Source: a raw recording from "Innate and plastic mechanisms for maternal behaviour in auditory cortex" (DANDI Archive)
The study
The authors image calcium in excitatory or inhibitory neurons of the auditory cortex of female mice during pure tones, recorded pup distress calls, and calls morphed to be faster or slower. They ask how much of the cortex's sensitivity to pup calls is innate, and how experience with pups and oxytocin shape it.

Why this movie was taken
It is one of many recordings made to compare cortical responses to call tempo across animals with different experience; it was not chosen for what it shows. This virgin female was co-housed with a mother and litter and tested for pup retrieval every 12 h. During co-housing, slowed calls were played while her oxytocin neurons were inhibited with halorhodopsin; she was imaged 24 h after her first retrieval. Here, calls with changed inter-syllable intervals are played; sound times are not stored. Two-photon imaging in vivo, one grey panel: synapsin-driven GCaMP6f in neurons, brighter when calcium rises with firing. 232 frames, about 0.256 s apart (59.14 s), excerpted from raw frames 503-736 of 1623. A 3-frame (0.8 s) running mean and slight smoothing blur fast events. Contrast is fixed; motion and bleaching are uncorrected. Scale and depth are not recorded; the picture may be rotated or mirrored.

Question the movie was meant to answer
Does calcium in auditory cortex neurons change while tempo-morphed pup calls are played, and if so in which cells and when?

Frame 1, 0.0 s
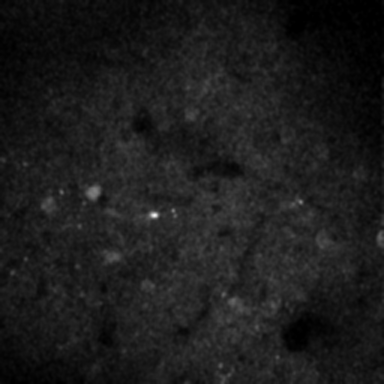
This patch of auditory cortex is mostly quiet at the start, with low calcium in nearly all its neurons. Its cell bodies sit in a felt of dendrites and axons, the neuropil, which gives the diffuse GCaMP6f haze; the dark gaps and branching streaks are probably blood vessels, which carry no indicator. When a cortical neuron fires, calcium enters through voltage-gated channels and GCaMP6f brightens within a few hundred milliseconds, then dims as pumps and exchangers clear it. Excitatory cells receive thalamic and local input, while inhibitory cells limit who fires and when; the synapsin promoter labels both, so type cannot be told here.

The experiment asks whether pup calls with altered inter-syllable gaps recruit particular cells, in a female who has begun retrieving pups after hearing slowed calls with her oxytocin neurons inhibited.

Only a few somata stand above the neuropil: one evenly bright, a paler neighbour, several faint ones, and one cut by the field's edge. One frame cannot separate recent firing from high expression, and an evenly filled soma may simply have indicator in its nucleus. The brightest body is smaller than a soma, perhaps an active process or autofluorescent lipofuscin; if it never varies, the latter becomes likelier.

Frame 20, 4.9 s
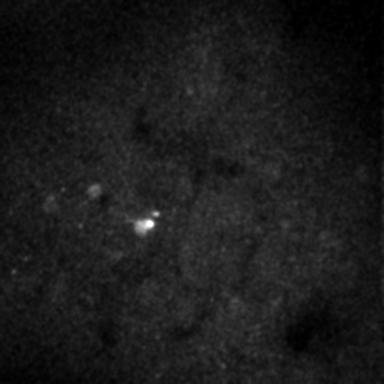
Several thin neurites probably carry a brief calcium rise: separate branched and straight processes brighten faintly by 2.6 s, peak near 3.3 s, have lost half their signal by 4.1 s and are nearly gone by 5 s, while nearby somata hold steady until about 4.6 s. That rise and decay suits GCaMP6f following a short burst of spikes. Because the processes light up together, they may be dendrites or axons of one neuron whose soma lies outside the plane, or of a few co-active cells. No visible soma clearly joins in.

The small brightest body also intensifies from 1.5 to 4.1 s, in step with the neurites, which makes fixed lipofuscin less likely and hints that it belongs to the same active cell. At 4.9 s a soma-sized body with a thin process appears against it, but other somata fade and vessel shadows change simultaneously, so brain movement has probably shifted the plane. The compact body may therefore be part of a calcium-rich neuron just out of focus; its apparent enlargement at 4.9 s is not evidence of new firing. Without sound times, neither signal can be tied to a call.

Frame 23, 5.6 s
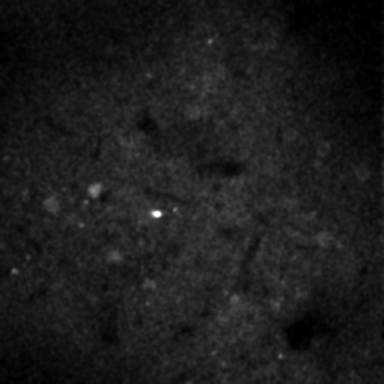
The tissue has probably moved back toward its earlier depth, so this interval shows no convincing new firing. The bright soma and its thin process are still present at 5.4 s but gone by 5.6 s, too abrupt for GCaMP6f, whose signal fades over hundreds of milliseconds as calcium is cleared. Over the same frames vessel shadows sharpen and several faint somata reappear in the neuropil, as expected if the whole plane shifted.

The compact body that remains is not the bright spot that lay against the soma at 4.9 s, as my last note could suggest: it sits just beyond it, was dim then, and brightens as the soma disappears. A fainter spot now lies farther out still. These may be sections through one oblique dendrite of that calcium-rich neuron, crossing the plane at different points as depth changes, though separate processes are possible. The compact body's earlier brightening could therefore also be partly movement.

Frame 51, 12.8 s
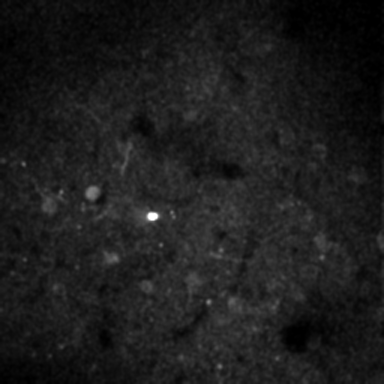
One neuron, below and to the side of the compact bright body, fires here, the first strong somatic response in this movie. Its soma is slightly brighter by 6.9 s, and by 7.9 s both soma and one attached process, probably a dendrite, are strongly lit. The evenly filled soma nearby and the vessel shadows barely change, so movement is a poor explanation. GCaMP6f then dims over about four seconds, with a shoulder near 9.7 s, slower than expected after a single spike. The cell probably fired a burst that tapered off, with pumps and exchangers clearing the calcium.

Two other cells respond weakly in turn: a ring-like soma beside the large vessel shadow near 9.5 s, and the soma cut by the field's edge near 11.3 s. Recruitment is still sparse, and whether a call drove it cannot be told.

By 12.8 s thin neurites rise again together, and they are the same processes that lit near 3.3 s. Neighbouring somata hold steady and the compact body brightens with them, so this is probably a second calcium event in the same set, perhaps one neuron's dendrites.

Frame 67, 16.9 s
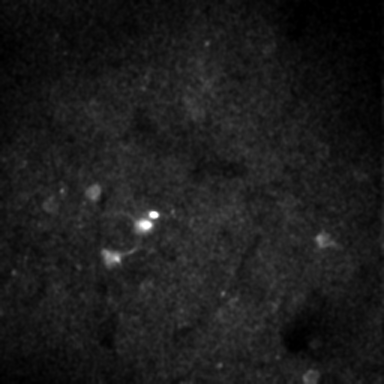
Several neurons fire in overlapping bursts. The neurite event begun at 12.8 s is real: the same processes as near 3.3 s peak at 13.6 to 13.8 s at steady depth and mostly fade by 14.8 s. A lower central soma brightens with them, peaking near 13.8 s, so at least one visible cell body joins this event.

At 14.1 s the plane shifts and two bright processes converge on the soma beside the compact body. By 16.9 s that soma is back in view, just as bright, but its processes are much fainter. Some of the shared neurites are therefore probably its dendrites, active around 14 s, though depth is not identical at the two visits. The soma's abrupt comings and goings still reflect movement.

The soma on the far side of the field is already brighter at 14.8 s and stays high near 15.6 to 16.1 s, with calcium filling a long process, probably a dendrite. Its drop at 16.9 s coincides with the depth shift. The neuron that fired near 7.9 s responds again, brightening from 15.1 s to a peak near 16.6 s. The ring-like soma beside the large vessel shadow joins from 16.4 s. The shared timing may reflect common input, but no call can be assigned.

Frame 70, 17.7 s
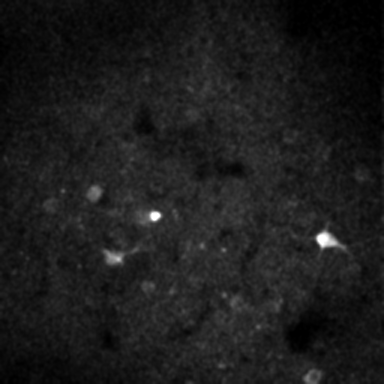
The neuron on the far side of the field fires again, more strongly than in its burst near 16 s. Its soma is already brighter at 17.2 s and climbs to 17.7 s, when calcium fills a thick tapering process and several finer ones, probably dendrites. Most of this is probably real spiking: the rise starts while the soma beside the compact body holds steady, although the last step coincides with a depth shift. A climb over three-quarters of a second suggests repeated spikes adding calcium faster than it is cleared. The ring-like soma beside the large vessel shadow is also brightly lit, about as strongly at 17.7 s as in its peak near 16.6 s, so it shares this active period.

The neuron that had been bursting with them falls until 17.4 s, but partly because the plane has moved. When it refocuses at 17.7 s its soma and process are bright again yet below the level of 16.6 s, so it is not climbing with the far neuron. Their bursts overlap without rising and falling together, which weakens the idea of one shared drive. The soma beside the compact body drops out between 17.4 and 17.7 s as vessel shadows sharpen, too abrupt for calcium clearance.

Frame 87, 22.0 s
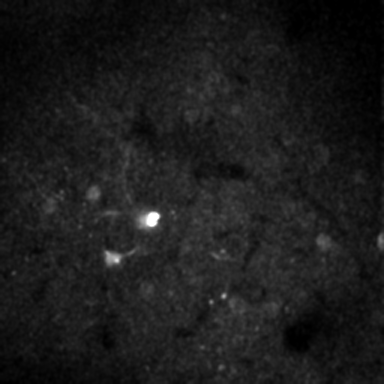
The far neuron ends its burst and clears its calcium: its soma dims steadily from 17.7 to 22.0 s, and its fine processes fade within the first second or so. A smooth fall over about four seconds, in place, suits extrusion and GCaMP6f unbinding after many spikes, perhaps with a few late ones, rather than a jump in depth. The ring-like soma beside the large vessel shadow fades over the same seconds.

Activity passes to other cells. The pale soma beside the evenly filled one brightens by 19.2 s with a thin process, then fades by 22.0 s, while its neighbour stays steady until the end, so it probably fired. The soma cut by the field's edge brightens from 20.0 to 20.5 s, peaks near 21.5 s and stays lit.

The neuron first seen firing near 7.9 s climbs again from 21.0 s to a peak near 21.8 s. The neurites that lit near 3.3 and 13.6 s rise with it, from about 20 s to 21.8 s. Both peaks come before the plane shifts at 22.0 s, when the compact body enlarges and the evenly filled soma pales, so they are probably real. The same processes have now lit three times, which suits one neuron or one fixed group of fibres.

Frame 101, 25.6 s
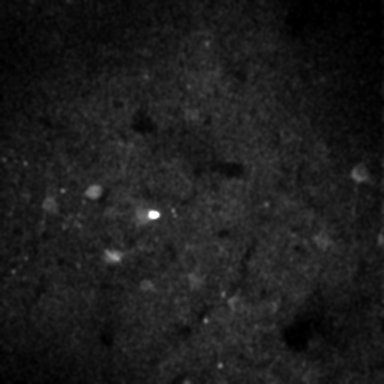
Activity moves to other neurons while the earlier bursts end. The lower central soma is dark at 21.2 s, lights up by 22.5 s and peaks near 23.0 s with thin processes on two sides, then mostly fades by 24.6 s. It is bright at 23.0 and 23.3 s, when the vessel shadows are sharp, so it probably fired. The soma beyond the far neuron, toward the field's edge, is faint at 23.3 and 24.3 s but clearly lit at 25.6 s. The compact body looks alike at those times, so depth was probably similar and the rise is likely new spiking. The cell's darker centre suits GCaMP6f excluded from the nucleus. The far neuron and the edge-cut soma keep dimming, consistent with calcium clearance.

The neuron first seen firing near 7.9 s dims at 22.5, 23.8 and 25.1 s and recovers between, while the compact body changes shape; movement explains this better than repeated bursts. At matched depths it declines. The neurites mostly fade by 23.3 s and stay faint at 23.8 s despite another shift, supporting a real calcium event near 22 s, although one faintly reappears with the 25.1 s shift.

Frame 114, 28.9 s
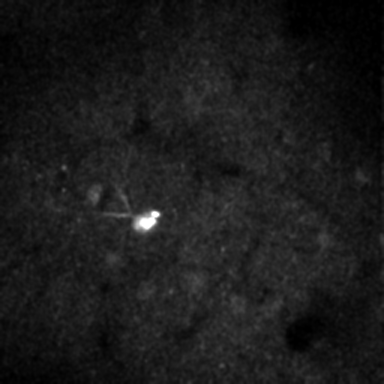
The neuron beyond the far neuron, toward the field's edge, ends its burst. Its soma and a thin descending process, probably a dendrite, are brightest at 26.1 s, and the soma is dimmer by 27.1 to 27.9 s. The compact body and vessel shadows change little over that time, so this fall is probably calcium clearance. The neuron first seen firing near 7.9 s stays lit until 27.1 s and is only slightly dimmer at 27.9 s, with no clear new burst. The lower central neuron probably fires again: its soma nearly doubles in brightness by 28.2 s, before any depth jump, and thin processes stand out on its sides at 28.7 s.

Between 28.2 and 28.4 s the tissue probably jumps in depth: the soma beside the compact body appears, while other lit somata fade and vessel shadows blur. A faint glow already marked its place, as expected of a bright cell just out of focus. Two thin processes converge on it, supporting the idea that some nearby neurites are its dendrites. They are much brighter than at 25.1 s, when a similar shift brought part of the same cell into view, and they strengthen to 28.9 s. That suggests the cell is also firing, though a difference in depth cannot be excluded.

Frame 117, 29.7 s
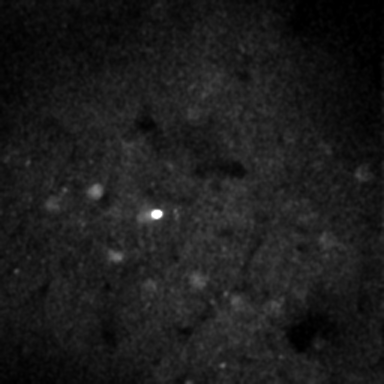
No neuron convincingly starts firing here; the tissue is probably moving back to its earlier depth. The soma beside the compact body shrinks from a saturated cell at 28.9 s to a faint glow by 29.7 s. Meanwhile the evenly filled soma, the pale cell beside it and the neuron first seen firing near 7.9 s regain contrast, and the vessel shadows sharpen. Calcium clearance in one neuron would not restore its neighbours. The lower central soma, already lit before the jump, is also bright again at 29.7 s, as expected of calcium that outlasted the shift or of a few more spikes.

Two bright lobes lie between the saturated soma and the compact body at 29.2 and 29.4 s, then only the compact body remains. This supports the earlier guess that the plane crosses an oblique dendrite of one calcium-rich neuron, although the running mean may blend two depths and two separate processes remain possible.

The two thin processes do not fade together: one is nearly gone by 29.2 s, the other lasts until 29.4 s, as expected of dendrites leaving the soma at different angles. Their loss goes with the shift, so it does not show how the cell's calcium decayed.

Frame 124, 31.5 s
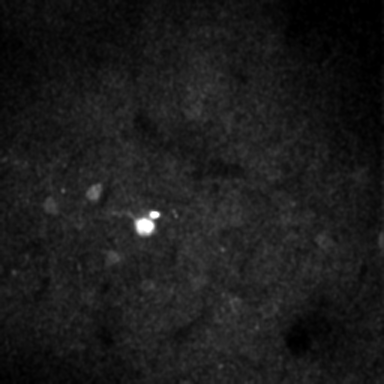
These neurons mostly finish earlier activity from 29.7 to 31.2 s, with the vessel shadows and most lit somata holding steady. The lower central soma is brightest near 30.0 s and has lost almost half its signal by 31.2 s at a similar depth, so it is probably clearing calcium from its recent firing. The neuron first seen firing near 7.9 s dims a little by 31.2 s, perhaps also from continued clearance, though slow drift could do the same. The soma cut by the field's edge is back by 30.7 s, before any large depth jump. It may be firing again, but the tissue also slides slightly sideways, which could bring more of the cell into view.

By 31.5 s the plane has probably jumped again. The soma beside the compact body is suddenly saturated, with one thin process, while its neighbours fade and vessel shadows blur. This soma is very bright on repeated visits, which fits persistently high indicator or calcium better than bursts that happen to coincide with movement. Saturation hides any firing on top. The compact body remains beside it, but whether they belong to one neuron is still unresolved.

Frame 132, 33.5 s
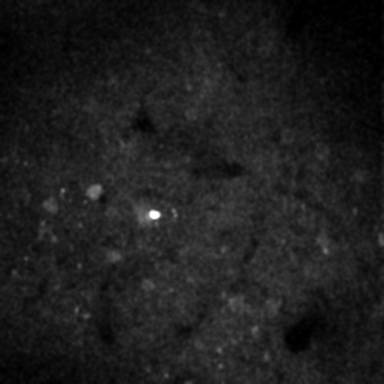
Scattered fine processes probably show a brief calcium rise. Several beaded processes and points, near the pale soma, beside the far neuron and toward the lower edge, are brighter at 33.3 to 33.5 s. They were weaker or absent at 32.3 to 32.5 s, when the soma beside the compact body had also dropped out, so a similar depth did not reveal them before. These are not the branched processes that lit together near 3.3, 13.6 and 22 s, which stay dark here. A different set of dendrites or axons is therefore active, driven by sound or spontaneously, and the earlier set's return every 8 to 10 s does not continue. No visible soma clearly fires with them.

The tissue also moves: the saturated soma is lost by 32.3 s, partly returns at 32.8 to 33.3 s, and is lost again at 33.5 s. When it partly returns, a bright lobe lies on its side facing the compact body, as at 29.2 s. This repeated arrangement favours real anatomy over blended depths, perhaps the soma tapering into an oblique dendrite, though continuity is unproven.

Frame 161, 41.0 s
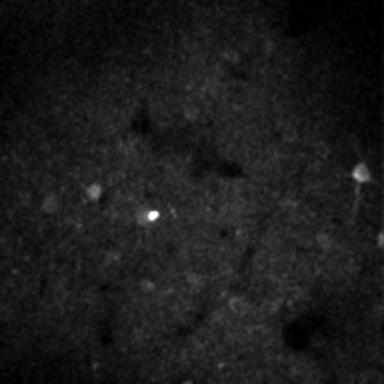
Activity passes through several cells in turn. The evenly filled soma fires first: it brightens by half between 36.4 and 37.1 s with a thin process beside it, then decays over two to three seconds. It never exceeded its resting level through the earlier depth shifts, which only dimmed it, so this is probably spiking. A filled nucleus has not silenced this cell.

A cell far from the others, near the upper vessel shadows, is not evident at 37.4 s, clearly lit at 38.4 s and mostly faded by 39.7 s, leaving a faint ring that suits GCaMP6f kept out of the nucleus. A small body between two vessel shadows in the lower part of the field follows, absent at 38.7 s, brightest at 39.4 s and nearly gone by 40.7 s. The neuron beyond the far neuron, which fired near 26 s, then responds again: only a faint outline until 40.2 s, it is strongly lit at 41.0 s, with calcium in the same descending process. The edge-cut soma rises with it. The compact body and main vessel shadows stay largely steady, so real spiking is likely. The far neuron remains faint, so its neighbour's drive is not simply shared. Whether calls drove these bursts cannot be told.

Several points seen at 33.5 s are gone by 34.8 s at a similar depth, so that rise looks real; others near the lower edge light separately at about 35.3 and 37.6 s.

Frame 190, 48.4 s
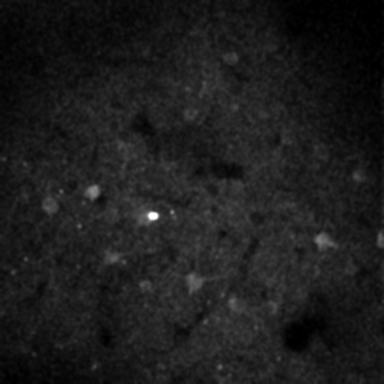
Activity continues to pass between neurons in this patch, ending with several at once. The cell below and beside the compact body, probably the one first seen firing near 7.9 s, has brightened with a thin process by 42.2 s. A small depth shift stretches the compact body then, but the cell stays lit at 43.5 s after that shape returns, so it probably fired.

The far neuron is dim at 43.5 s and intensely lit at 44.5 s, with calcium filling its soma, thick tapering process and finer dendrites, probably a burst of spikes. Its finest processes fade by 45.8 s while the soma is still dimming at 48.4 s. Thin dendrites probably clear calcium faster because they have more membrane per volume. The neighbour beyond it was already clearing calcium, so these two again respond separately.

The lower central neuron fires clearly: dark at 46.8 s, it peaks near 47.9 s with thin processes leaving on several sides, and is already dimming by 48.4 s. The cell near the upper vessel shadows, last lit at 38.4 s, flares again and peaks in the same frame. The edge-cut soma follows, bright at 48.4 s. Vessel shadows change little, favouring firing. Three cells active within about half a second may share an input, but no call can be assigned.

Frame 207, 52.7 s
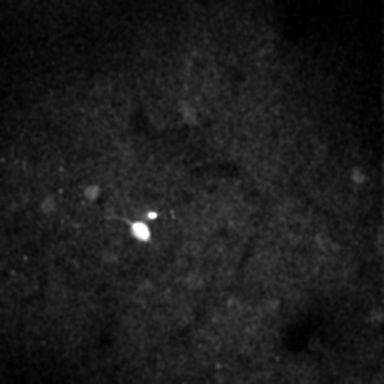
Single neurons keep taking brief turns. The lower central neuron's burst is already ending: its soma is dimmer by 49.2 s and its thin processes are gone, while the compact body and vessel shadows hold, so calcium clearance after a few spikes is likely. The upper cell and the edge-cut soma that lit with it fade too. The far neuron loses the rest of its signal more slowly, being faint by 52.0 s. The neuron beyond it, dim at 49.2 s, is strongly lit at 50.7 s with its descending process, as near 26 and 41 s. It fades slightly by 52.0 s at similar depth, so this is probably a third burst.

Scattered points also brighten at 50.7 s and mostly fade by 52.0 s, two of them strongly, one central and one toward the upper vessel shadows. Most are not part of the set that lit near 3.3, 13.6 and 22 s; only its branched process shows, weakly. They are probably separate axons or dendrites rather than a return of that event.

The split body at 49.9 s and the saturated soma at 52.7 s accompany dimmed neighbours and blurred vessels, so they probably reflect depth shifts rather than firing.

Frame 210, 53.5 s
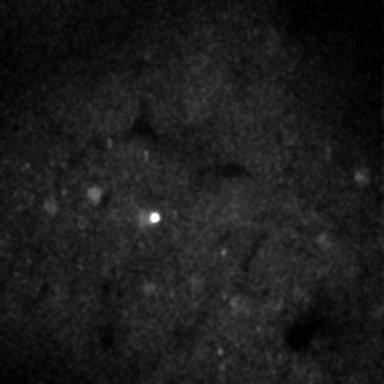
No neuron clearly starts firing here. The soma beside the compact body stays saturated from 52.7 to 53.3 s and is gone by 53.5 s, far faster than GCaMP6f signal fades as calcium is cleared. Vessel shadows sharpen in the same step, so the tissue has probably moved back in depth. The neuron beyond the far neuron stays weakly lit, consistent with calcium left over from its burst.

Before it leaves the plane, the saturated cell shows its long thin process and, by 53.0 to 53.3 s, a shorter one from the opposite pole. Its shape is therefore roughly bipolar in this section, though that does not identify its type. The glow left at 53.5 s lies toward the compact body rather than over the soma's centre, again favouring an oblique taper or dendrite between them; continuity remains unproven.

Two points, one central and one near the lower edge, are already bright at 53.3 s, before the soma disappears. They may begin another neurite calcium event, but blurring vessel shadows then make a small shift equally possible.

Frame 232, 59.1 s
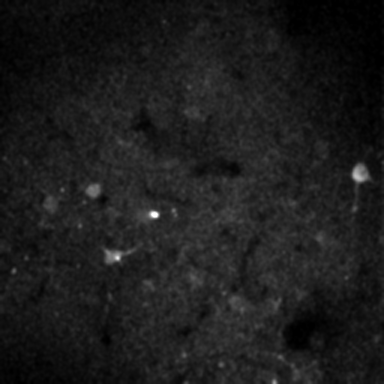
The patch ends as it has run throughout, with brief bursts in a few neurons. The lower central neuron, faint at 53.5 s, is lit at 54.5 s, has lost almost half its signal by 55.3 s and stays dim to 57.3 s. This is the same cell that fired near 48 s. The compact body keeps its shape during that fade, so calcium clearance after a few spikes is likely.

The neuron beyond the far neuron is bright again at 54.5 s. It peaks near 54.8 s well above its level at 52.2 s, at similar depth, so it probably fired anew rather than only returning to focus. It rises once more to 56.8 s.

The split body and dimmed neighbours at 58.1 s reflect another depth shift. After the plane returns at 58.6 s, two neurons climb together over the last half second: the neuron beyond the far neuron, with its descending process, and the neuron first seen firing near 7.9 s, soma and process. Other somata hold steady over those frames, so both are probably spiking. A tangle of neurites near the lower edge brightens too, not the set seen early on. Common input is possible, but one coincidence cannot show it. Some cells clearly respond repeatedly; without sound times, call tempo cannot be linked to them.

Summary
This patch of auditory cortex works by sparse firing. Most neurons stay at low calcium while a few cells burst, singly or in small overlapping groups. Spikes open voltage-gated calcium channels and GCaMP6f brightens; pumps and exchangers then clear the calcium over seconds. The neuron first seen firing near 7.9 s probably fires again near 16.6, 21.8, 42.5 and 59.1 s. The far neuron bursts near 16, 17.7 and 44.5 s, with calcium filling its dendrites; its fine processes dim before the soma. The neuron beyond it is active near 26, 41, 50.5, 54.8 and 59.1 s. The lower central neuron responds about five times, near 13.8, 23, 28 to 30, 47.9 and 54.5 s. Others respond less often, including the evenly filled soma at 37.1 s and a ring-like soma at 16.6 and 17.7 s. One set of neurites lights together near 3.3, 13.6 and 21.8 s; points and processes lit later are mostly different ones. Brain movement repeatedly carries a very bright soma into the plane, so its appearances alone are not counted as firing.

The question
The movie answers this partly. Calcium does change in some neurons during the recording. The clearest cases are the neuron lit with its process at 7.9 and 59.1 s but faint at 41.0 s, the far neuron between 43.5 and 44.5 s, the neuron beyond it at 41.0 s, and the lower central neuron at 47.9 s. The steadier somata and vessel shadows looked similar across these rises, which favours spiking over movement. Whether calls or their tempo caused any response cannot be told: sound times are missing, and spontaneous bursts would look the same. Nor can one animal's recording show effects of experience or oxytocin.

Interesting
1. Two nearby cells, the far neuron and the one beyond it, mostly fire separately, yet other cells sometimes join in: the lower central, upper and edge-cut cells within about half a second near 48 s. They may differ in input or inhibition. I am fairly sure of the timing, unsure of the cause, and chance coincidence is not excluded. Motion-corrected traces aligned to sound, with cell-type labels, could test this.

2. The same neurites light three times in the first 22 s, before or apart from depth shifts, and only weakly if at all afterwards. They may be dendrites of the bright soma beside the compact body: near 14 and 28.7 s its processes are about two to five times brighter than on visits of similar depth near 25, 33 and 50 s. Confidence in the recurrence is high, in that origin moderate. Fast volumetric imaging and sparse labelling would trace it; silent trials would show whether the events are spontaneous.

3. The soma beside the compact body is very bright on most visits. It may overexpress indicator, hold high resting calcium or fire steadily; an oblique dendrite may link the two bodies. Confidence in the brightness is high, in the explanation low. A depth stack would test continuity; a second structural marker, lower gain and targeted recording would separate expression from firing.

